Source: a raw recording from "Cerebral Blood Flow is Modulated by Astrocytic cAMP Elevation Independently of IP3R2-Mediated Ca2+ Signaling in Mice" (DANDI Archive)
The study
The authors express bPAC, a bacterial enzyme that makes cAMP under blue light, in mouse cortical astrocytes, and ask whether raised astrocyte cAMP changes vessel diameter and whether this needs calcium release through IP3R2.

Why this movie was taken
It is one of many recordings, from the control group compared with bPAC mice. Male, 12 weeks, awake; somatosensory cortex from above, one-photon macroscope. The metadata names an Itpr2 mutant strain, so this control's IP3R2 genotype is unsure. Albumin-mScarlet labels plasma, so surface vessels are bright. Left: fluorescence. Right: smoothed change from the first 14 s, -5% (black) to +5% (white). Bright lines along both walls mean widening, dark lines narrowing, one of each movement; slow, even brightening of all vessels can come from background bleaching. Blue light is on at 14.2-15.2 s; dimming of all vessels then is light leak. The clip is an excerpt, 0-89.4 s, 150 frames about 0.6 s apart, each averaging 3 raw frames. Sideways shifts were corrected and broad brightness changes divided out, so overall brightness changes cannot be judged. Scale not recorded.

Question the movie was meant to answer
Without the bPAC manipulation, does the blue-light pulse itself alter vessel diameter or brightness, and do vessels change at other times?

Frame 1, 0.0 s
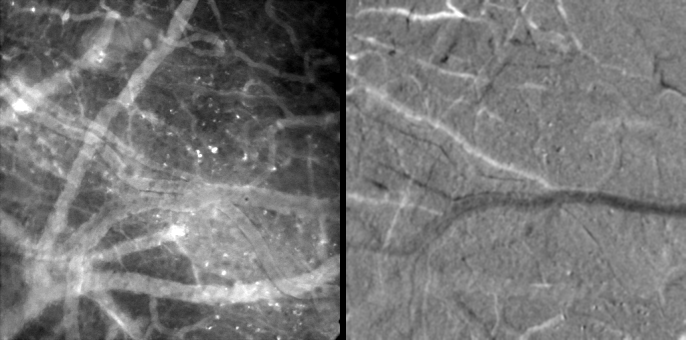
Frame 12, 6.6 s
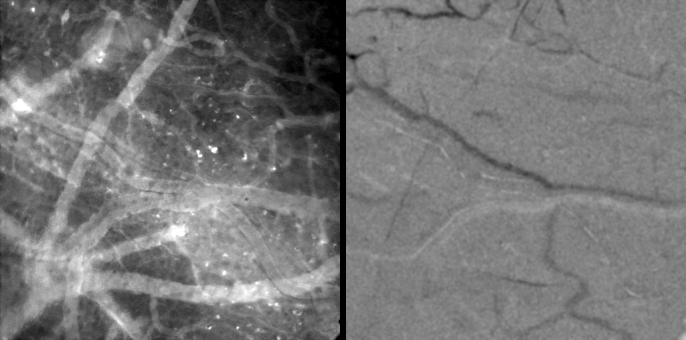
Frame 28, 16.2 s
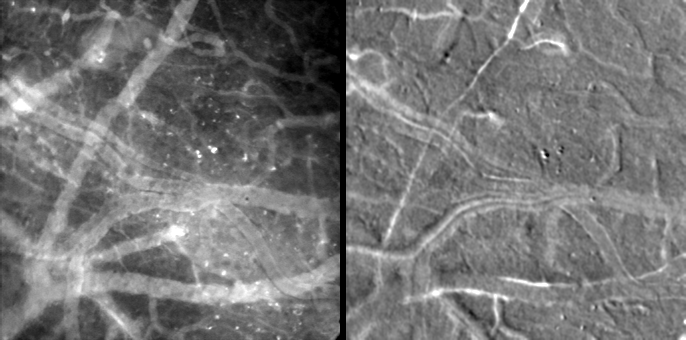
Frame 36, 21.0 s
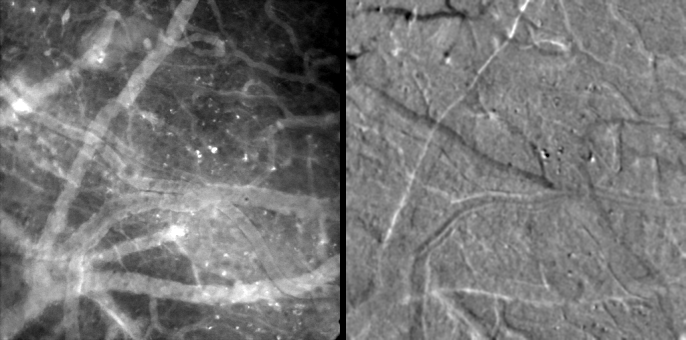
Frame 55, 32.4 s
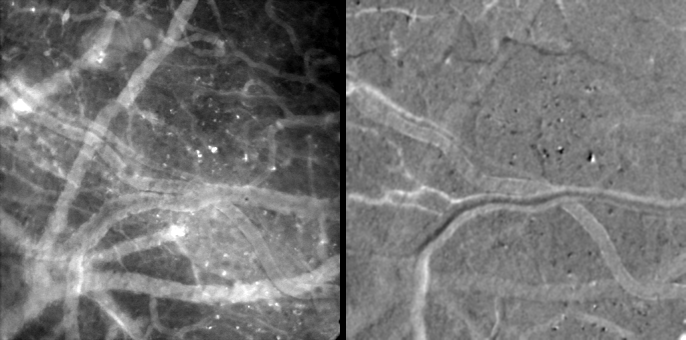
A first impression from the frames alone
A non-bPAC control shows brief vessel widening and brain movement at the blue pulse. Seen: relief-like tissue texture begins in the first sample with light on (14.4 s), and both walls of the large lower vessel brighten from 15.6 to about 18.0 s. A paired-wall widening of the same vessel, joined by the steep vessel, recurs at 51.6-53.4 s after movement without light. Inference: startle or arousal is the simplest cause of both, but direct relaxation of smooth muscle by blue light is not excluded for the first. It matters because an early component like this could be mistaken for a bPAC effect. One trial cannot separate the causes.

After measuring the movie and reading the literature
Control mice's vessels widen at the light flash
In five recordings from awake control mice, at least one brain-surface vessel widened by about a tenth within three seconds of a blue flash; another paper using nearly the same set-up already reports this in control mice and suggests they saw the light and startled.

What could not be tested comes first: there was no sham pulse, masked eye, dose series or behaviour record, so the cause of the widening remains inferred.

What is seen is solid for one vessel. In this awake control mouse the lower vessel widens by 8% at 15.6 s and 11% at 16.2 s, falling to 3.5% by 18.0 s; a second method gives nearly 10%. A neighbouring branch stays flat. Injected shifts, blur, gain and offset do not imitate this, while injected widening is recovered slightly too small. The walls share the displacement unevenly along the vessel, and the steep vessel's smaller change is less secure. A similar 11.4% event follows at 52.8 s without light, after tissue movement.

Excerpting and averaging could not create the widening: the clip covers the pulse with 14 s before it, and averaging three raw frames only blurs time to 0.6 s, which limits latency estimates. Correction of sideways shifts and broad brightness cannot easily change a wall-to-wall width; the raw, unprocessed frames were not examined.

It repeats. At least one vessel widened after the pulse in 5 of 5 other movies, four control and one bPAC, by 10-14%. Those vessels were chosen by eye. An automatic sample gives a weaker result: 51 of 276 segments rank in the top 5% of their own control windows, against about 14 expected if independent, and only 4 of 42 in the main movie. The response is thus local, and the main movie alone could be chance.

Movement after the light exceeded 3 SD in 5 of 6 movies, onset varied among recordings, and 3 of 6 had light-free events of similar size. These favour the mouse noticing the light. Against this, other2 moved little, two movies had no comparable light-free event, and movement and width were inconsistently related elsewhere. Vessel type is unproven: fluctuating vessels were the responders in only 2 of 6 movies in the unselected sample. Direct relaxation by blue light, published in naive mice, is not excluded.

None of this is new. PMC10487464, which I opened, reports 17.9% widening of control arterioles after an LED in nearly the same preparation, suggests visual sensing and startle, and concedes that direct light effects cannot be excluded. The source paper could not be found; its record lists controls and startle as comparisons. The practical point, limited to these recordings, is that an early widening after the pulse cannot by itself be credited to bPAC.

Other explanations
1) Direct relaxation of arterial muscle by blue light, about 20% as main cause, and possibly contributing. For: published in naive mice, arterioles and not veins; 6 of 6 movies respond; 2 of 6 show no comparable light-free event. Against: similar light-free events in 3 of 6; variable onset; published threshold about 12-25 mW/mm2 against 3 mW over about 2 x 2 mm in a related study. Power in this recording not found.

2) Passive distension from movement-driven venous pressure, about 8%. For: movement around onset in 5 of 6; vessel type unproven. Against: hand-measured large quiet vessels change by less than about 3%.

3) Movement, focus, light leak or processing artefact for the main width change, about 4%. Against: injection tests, flat neighbour, peak after the light. It may still affect the steep vessel.

4) Chance vasomotion, about 3% across 6 movies. Rank tests gave 0.033, 0, 0.033, 0, 0, 0 of 122 windows as large, but vessels were chosen after seeing the response; the unselected sample gives 51 of 276, a smaller excess with neighbouring segments not independent. In the main movie alone chance is not excluded.

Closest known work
PMC10487464 (2023; opened, passages read): awake mice, albumin-mScarlet, thinned skull over somatosensory cortex, macroscope, 465 nm LED. Control arterioles widened 17.9+/-1.2% (14 arterioles, 5 mice) against 14.5+/-1.2% in Opto-alpha1AR mice; attributed conceivably to visual sensing of the LED and startle-related brain activity, with a direct blue-light effect not excluded. Same: the finding and both explanations. Differs: 3 s pulse, another actuator. Left as new: nothing of substance, only a 1 s pulse and the single-movie detail.

PMC5290324 (2017; opened, passages read): blue light dilates arterioles, not veins, in naive mice, with a calcium fall in smooth muscle. Differs: fibre delivery, higher intensity.

Not opened, abstract opening only: PMC7556878, locomotion dilates arteries in awake mice; PMC11931294, early haemodynamic decrease in large veins on locomotion; PMC4686123, light in the brain activates the retina and alters behaviour.

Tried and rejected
Global shift and sharpness were not specific: sharpness was normal at peak width and fell only at frames 31-35. Half-maximum widths of the upper-left and middle vessels were unusable (baseline SD 0.65-0.76 px). Movement-to-width correlation outside the pulse was inconsistent. The combined p value from hand-picked vessels is dropped as biased; the automatic sample replaces it and gives a weaker but present excess, and fails to confirm that fluctuating vessels are the responders in 4 of 6 movies. Frames 25-26 were dropped from the movement test because the light leak adds its own pattern. Searches on melanopsin and no-opsin controls found nothing closer.

